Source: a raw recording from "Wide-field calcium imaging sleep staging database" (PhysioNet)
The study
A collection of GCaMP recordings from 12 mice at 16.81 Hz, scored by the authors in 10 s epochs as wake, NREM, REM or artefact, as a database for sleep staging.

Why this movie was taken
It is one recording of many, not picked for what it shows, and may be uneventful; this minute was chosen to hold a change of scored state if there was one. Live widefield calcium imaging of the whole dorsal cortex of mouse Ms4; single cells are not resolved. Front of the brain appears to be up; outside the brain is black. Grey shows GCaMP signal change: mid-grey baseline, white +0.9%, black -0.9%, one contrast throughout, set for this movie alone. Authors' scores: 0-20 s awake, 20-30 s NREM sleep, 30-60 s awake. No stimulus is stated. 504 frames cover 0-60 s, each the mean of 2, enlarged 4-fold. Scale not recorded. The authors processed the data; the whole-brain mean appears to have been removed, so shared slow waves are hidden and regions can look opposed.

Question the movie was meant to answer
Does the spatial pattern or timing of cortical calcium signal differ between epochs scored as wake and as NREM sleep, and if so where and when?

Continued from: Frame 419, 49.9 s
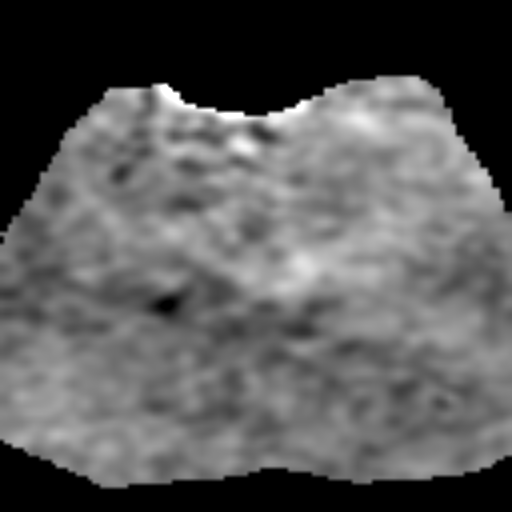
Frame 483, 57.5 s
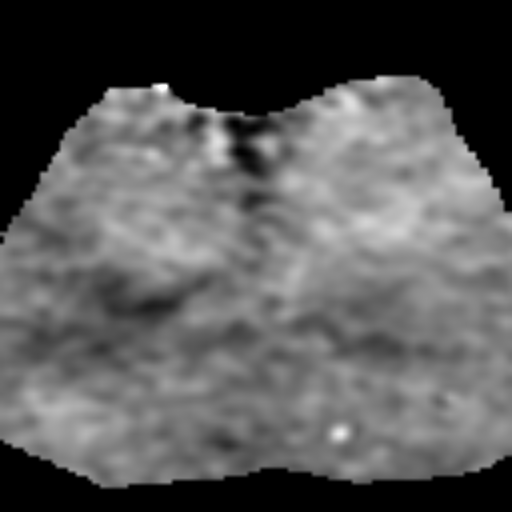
The scored-awake cortex keeps alternating between paired sensorimotor activation and weaker, one-sided patterns. At 51.7 s much of both hemispheres looks brighter for about 0.1 s while the midline and rear margin turn black, more like a brief movement than firing. By 52.4 s somatosensory cortex is modestly high on both sides and parietal-visual cortex low. At 53.7 s the high region lies more frontally. The rear margin blackens again at 54.4 s, and at 55.0 s the high region is a smooth somatosensory pair, with retrosplenial and medial visual cortex low. Callosal and thalamic input probably links the pairs. The contrast weakens at 56.2 s, then a motor-somatosensory band returns by 56.9 s, stronger in the hemisphere that led before, and persists to 57.5 s with parietal cortex behind it low unevenly on both sides.

The one-sided patch beside the midline persists to 51.4 s and recurs at 55.9-56.4 s without a saturated margin, so local firing gains support over my movement reading. The dark somatosensory spot recurs as streaks or a crescent at nearly the same site, so a vessel remains plausible.

The anterior midline darkens repeatedly but recovers at 53.7 s, fitting movement or sinus blood. A fixed bright point in posterior cortex appears within one frame at 50.5 s and outlasts every pattern, so it is probably not neuronal.

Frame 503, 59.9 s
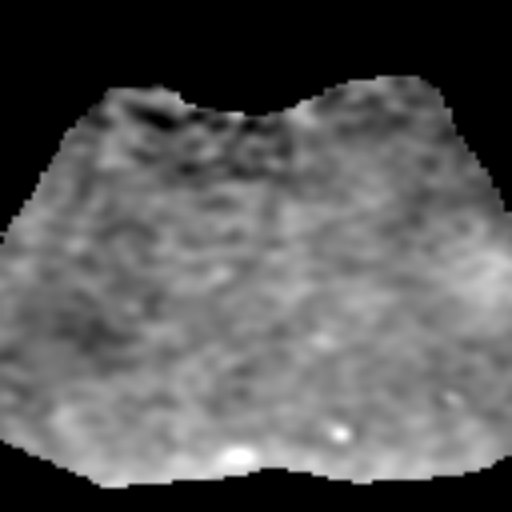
The scored-awake cortex makes one more sensorimotor activation, which shrinks to one side and ends with a weak asymmetry. The motor-somatosensory band has weakened by 57.7 s. Frontal and somatosensory cortex rises again at 58.1-58.2 s, to about +0.5% in one hemisphere and half that or less opposite, eases by 58.4 s and returns at 58.7 s, with parietal cortex low mainly in the other hemisphere. Shared thalamic or callosal drive could recruit the pair. It collapses by 58.9 s, and from 59.3 s a focus in probable lateral somatosensory cortex stands alone while the opposite parietal low weakens. Local recurrent firing or sensory feedback could sustain that focus, which is still present at 59.9 s.

The fragmented anterior midline and the abrupt, saturated spot at the rear midline probably reflect vessels or movement.

This minute gives no pattern unique to scored NREM. Strong bilateral parietal activation and brief visual bursts recur from 20 to 30 s, but both continue to about 33 s in scored wake. One short NREM epoch, without the shared signal, cannot exclude a difference.

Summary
Callosal, thalamic and arousal inputs are known to link areas of the dorsal cortex. GCaMP here reports each area's pooled calcium relative to the rest. The scored-awake cortex began near its mean (0.0 s), then shared front-back swings across hemispheres, with a bilateral parietal rise at 11.6 s. Brief visual bursts, some lasting only 0.1-0.3 s, appeared at 5.4, 14.9 and 16.6-17.1 s, and a parietal activation, stronger in one hemisphere, at 18.3-18.5 s. During scored NREM, visual pulses at 20.0-20.8 s led into a bilateral parietal burst at 21.4-21.5 s; a one-sided visual burst at 26.7 s preceded another at 27.3 s. Visual cortex rose to its NREM maximum at 29.0 s and parietal cortex again at 29.8 s. Back in scored wake, both kinds of burst continued (visual 30.3, 30.9 and 31.7 s; parietal 31.5 and 32.7 s) and ended by 33.3 s. Each probably came from recurrent firing. Frontal-motor and somatosensory cortex then activated repeatedly (34.5-36, 38.9-41.7 and 58.2-58.7 s, more moderately at 45.3-46.0 and 57.0 s), perhaps with movement. By 59.9 s most cortex was near its mean, with a weak lateral asymmetry. Vessels and movement contributed at the margins, midline and fixed streaks.

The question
The movie answers partly, and only as a tendency. Posterior cortex was relatively high through most of scored NREM, but this did not follow the scores. It was as high relative to frontal-motor cortex at 18-20 s in wake as at 20-24 and 26.6-30 s in NREM, higher still at 30-33.3 s in wake, and low at 24-26.6 s inside NREM. The clear switch to frontal dominance came at about 33-34 s, not at 30 s. Bilateral parietal bursts and brief visual bursts occurred in both states, and delta-range pulse spacing did too; I saw no NREM-specific rhythm. Strong, sustained frontal activation occurred only in later wake. In two other recordings of this mouse, bilateral parietal peaks also fell in both scores. One 10 s NREM epoch, with shared slow waves apparently removed, cannot establish or exclude a state difference.

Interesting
1. Posterior bursts ran from about 18 to 33 s, overlapping both edges of scored NREM, and visual bursts disappeared after 36.0 s. Sleep-like activity might precede and outlast the scored epoch, or quiet wake may produce similar bursts. Confidence in the timing is high, in the cause low. Test with local field potentials, EMG and pupil recording, scored in shorter windows across many transitions.

2. The midline followed parietal activity by about 1 s, and fixed vessel-like streaks lagged the tissue around them by about 0.6 s, in this and two other recordings of the mouse. In other mice, blood volume lags firing by about 1.2 s in wake and NREM (PMC7758068), so delayed blood change left by imperfect correction is likely. A shared calcium fall, inverted by mean subtraction, is not excluded and could add the faster flicker near 20 s. Test by restoring the global signal, measuring reflectance and motion, and imaging mice with calcium-insensitive GFP.

3. One hemisphere repeatedly led frontal-sensorimotor activation (34.5-36, 41.7, 45.3-46.0 and 58.2 s), and an interior focus stood out at 35.8 s as the margin dimmed. Facial movement in awake mice goes with raised motor and somatosensory calcium (PMC9653484), so lateralised movement or its feedback is possible. Confidence is moderate that firing contributes, low that behaviour drives it. Brief rear-margin flashes at 3.2, 18.3, 32.3, 42.1, 51.7 and 54.4 s, all in scored wake, may mark movements. Test with face and body video and whisker EMG, then by blocking facial movement or sensory input on one side.

